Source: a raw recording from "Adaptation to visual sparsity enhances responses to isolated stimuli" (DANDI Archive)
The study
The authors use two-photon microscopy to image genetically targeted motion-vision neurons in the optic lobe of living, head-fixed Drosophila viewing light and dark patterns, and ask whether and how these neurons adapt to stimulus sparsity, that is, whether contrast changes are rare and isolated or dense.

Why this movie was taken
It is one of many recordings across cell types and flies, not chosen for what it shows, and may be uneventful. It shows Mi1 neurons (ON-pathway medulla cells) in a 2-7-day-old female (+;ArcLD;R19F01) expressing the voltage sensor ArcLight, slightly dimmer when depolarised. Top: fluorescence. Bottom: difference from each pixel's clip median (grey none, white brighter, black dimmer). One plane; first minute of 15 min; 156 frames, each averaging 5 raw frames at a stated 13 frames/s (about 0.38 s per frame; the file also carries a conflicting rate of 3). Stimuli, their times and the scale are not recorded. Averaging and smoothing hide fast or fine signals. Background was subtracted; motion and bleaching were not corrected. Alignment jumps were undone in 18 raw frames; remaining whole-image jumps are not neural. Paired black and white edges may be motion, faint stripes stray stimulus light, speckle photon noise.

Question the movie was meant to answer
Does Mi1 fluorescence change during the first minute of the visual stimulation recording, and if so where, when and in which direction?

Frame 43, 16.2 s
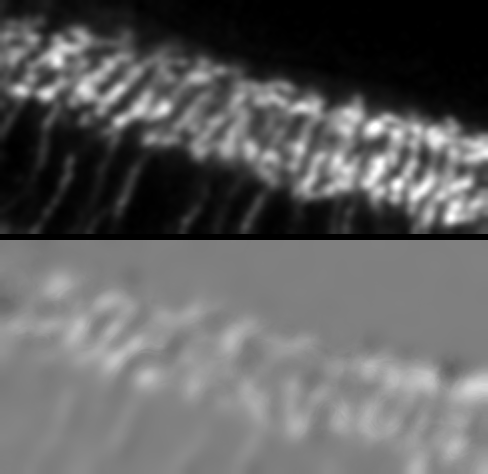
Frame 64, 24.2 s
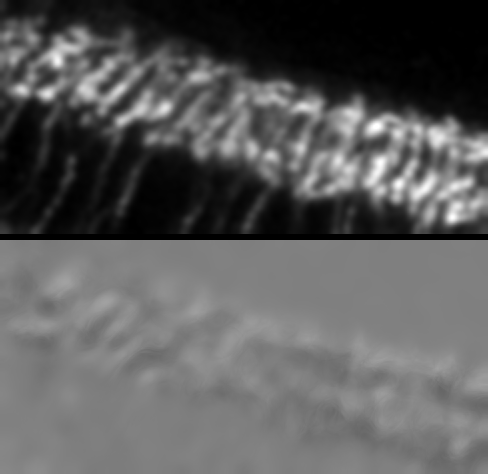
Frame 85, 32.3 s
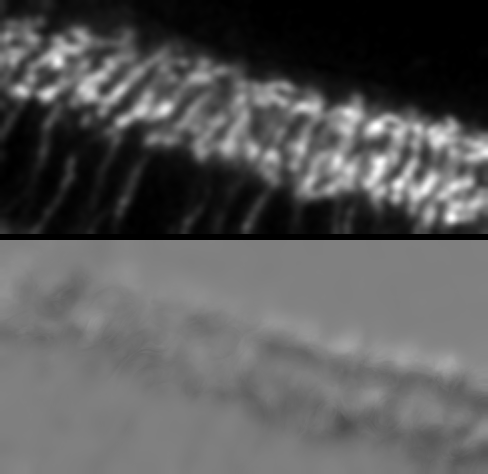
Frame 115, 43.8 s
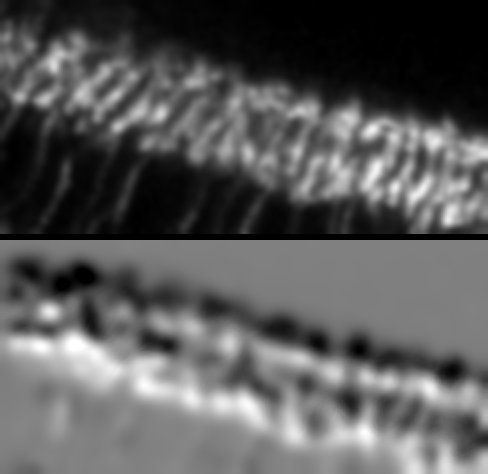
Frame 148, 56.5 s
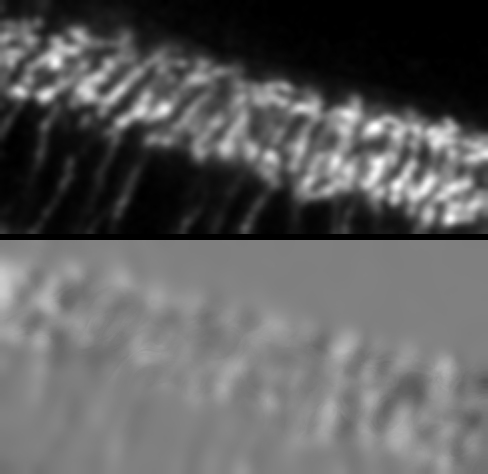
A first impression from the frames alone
Each roughly 2 s dim phase has three parts: early peak, partial recovery, then a second dimming. Seen: after the fall at 12.3 s the arbors are darkest by 12.7 s, partly recover at 13.1-13.5 s and dim again by 13.8 s. The order repeats near 20.4-21.9, 28.5-30.0, 52.7-54.2 and 56.9-58.5 s. ArcLight dims on depolarisation, so this reads as a transient, a sag and a slow second depolarisation. Known: Mi1 calcium responses to full-field light show a peak and plateau, and the inhibitory neuron C2 trims the peak. A peak and plateau do not predict the second dimming. Inference: it could be inhibitory feedback that itself wanes, delayed recurrent excitation in the medulla, a voltage component that calcium imaging hides, a light level that is not constant within the step, or slow sensor kinetics. Small displacements in several dim phases may distort it.

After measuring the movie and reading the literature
Fly neurons dip, rebound, then slowly re-dip in light
During two-second light steps a voltage dye in fly motion-vision cells dims briefly, partly recovers and then slowly dims again in 11 of 12 steps in one fly, but in only two of four flies with a measurable response is the slow part clearly tied to the light.

Mi1 cells carry brightening signals into the fly's motion circuit; with ArcLight, dimming means depolarisation. The tests that would settle the claim, a voltage-insensitive fluorophore, full-rate frames, a stimulus log and circuit silencing, could not be run here. What follows is a waveform, not a mechanism.

In the main fly the frame order alone shows early trough, partial recovery and re-dimming in 12 of 12 dim phases from 12.3 s; the re-dimming reaches 1 % in 11 of 12 and almost vanishes at 40.8 s. It survives in still frames, at all depths and in all strips, and scales with brightness. Averaging five frames blurs time but cannot create an interior rebound. Deconvolution suggests a brief transient followed by a ramp.

Light times are not recorded, but photon noise in the empty field of three sister movies rises as a 2.05 s square wave with the dim phases and is flat within each step. So the dim phase is light ON, and changing light is unlikely to explain the three parts. That the main fly saw the same light is inferred.

Several measurements cut against a general claim. My first cycle count was biased and is withdrawn. With unbiased windows the main fly gives 11/12 cycles (2.02 +/- 0.45 %; bright half -0.18 +/- 0.33 %), but this relies on alignment to its own fluorescence: an onset placed at 4.0 s gives 6/11. rec_16123824 gives 11/12 against known light times, with little fall in darkness. rec_16123766 also gives 11/12, but falls equally in darkness. rec_16123883 gives 7/12, and rec_16123866 3/11 with almost no response. The slow part is therefore clearly light-specific in two of four flies with a measurable response, two of five ArcLight flies in all.

Whether it is voltage is open. ArcLight time constants found (10-140 ms) are too short for a one-second ramp, but the fluorophore is pH-sensitive, and the uniform late change would suit a sensor effect as well as a shared input.

The nearest paper opened, PMC13211874, reports a peak falling to a plateau in Mi1 calcium, trimmed by C2. L1 has a sustained component and L3 contacts Mi1. Only the renewed dimming after recovery is left as possibly new, and the source paper and older voltage recordings could not be read.

Verdict: the observation is right for this movie; the transient and partial recovery are ordinary. The slow re-dimming is real in two flies, inconsistent in others, and the first reader's circuit explanations are untested.

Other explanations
(1) Slow decline not tied to light, about 25 % as the main account across flies. For: rec_16123766 and rec_16123883 fall as much in the dark half. Against: main and rec_16123824 are flat in the dark half (-0.18 +/- 0.33 and 0.41 +/- 0.40 %) with slope differences whose intervals exclude zero (main -3.06 to -0.24; rec_16123824 -5.89 to -3.15). The main interval includes zero if onset is put at 4.0 s.
(2) Sensor chemistry, about 25 %. For: pH-sensitive fluorophore (pKa about 7.1); the late-minus-middle change is spatially uniform in the main movie, as a sensor effect could be. Against: the published ArcLight-variant time constants returned (about 10-140 ms) are too short for a one-second ramp. Slow off-kinetics after long depolarisation affect recovery, not re-dimming. No inert-fluorophore control exists here.
(3) Light changing within the step, about 5 %: flat in three sister movies; not measurable in main. A moving pattern of constant mean light is not excluded, but strips show the same three-part order.
(4) Detector gain loss under stray light, about 3 %: multiplicative and uniform as gain loss would be, but present in main, where stray light is undetectable against the signal.
(5) Motion or focus, under 3 %.
(6) Waning C2 feedback, recurrent excitation or another slow input: compatible, untested.

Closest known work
Nearest paper opened: PMC13211874 (passages, not figures). Same: Mi1, full-field light flashes, peak falling to a lower plateau; C2 silencing enhances the peak. Differs: calcium, not voltage; no renewed rise described. What is left as new is only the slow re-dimming after the recovery, light-specific in 2 flies. Also opened: PMC8967382 (L1 transient plus sustained calcium, L3-Mi1 synapses, so a sustained part is unsurprising); PMC4242678 and PMC4658195 (ArcLight kinetics and pH); PMC8371135 (no Mi1 step waveform in the passages returned). Not available: the source paper, Yang 2016 voltage imaging and whole-cell Mi1 recordings, where an earlier report is most likely.

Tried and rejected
Rejected as causes: motion (registration, still frames), additive background error (brightness regression), a sweep along the band (strips), changing light (dark-noise light meter in three sister movies).
Rejected from my own evidence: the max/min cycle count of a check, which is biased, and with it the earlier claim of 10/12 in rec_16123883 (7/12 in window means).
Could raw processing make it? Averaging 5 frames is a 0.38 s boxcar: it blurs a peak-plateau but cannot add an interior rebound and second trough to one. Smoothing is spatial. Subtracting the dimmest tenth is additive, while the effect is multiplicative. Alignment jumps were undone in 18 raw frames; the effect is in many still frames. It is a single plane, so slight focus change cannot be fully excluded. Only the first minute of 15 was seen, so later persistence is unknown.

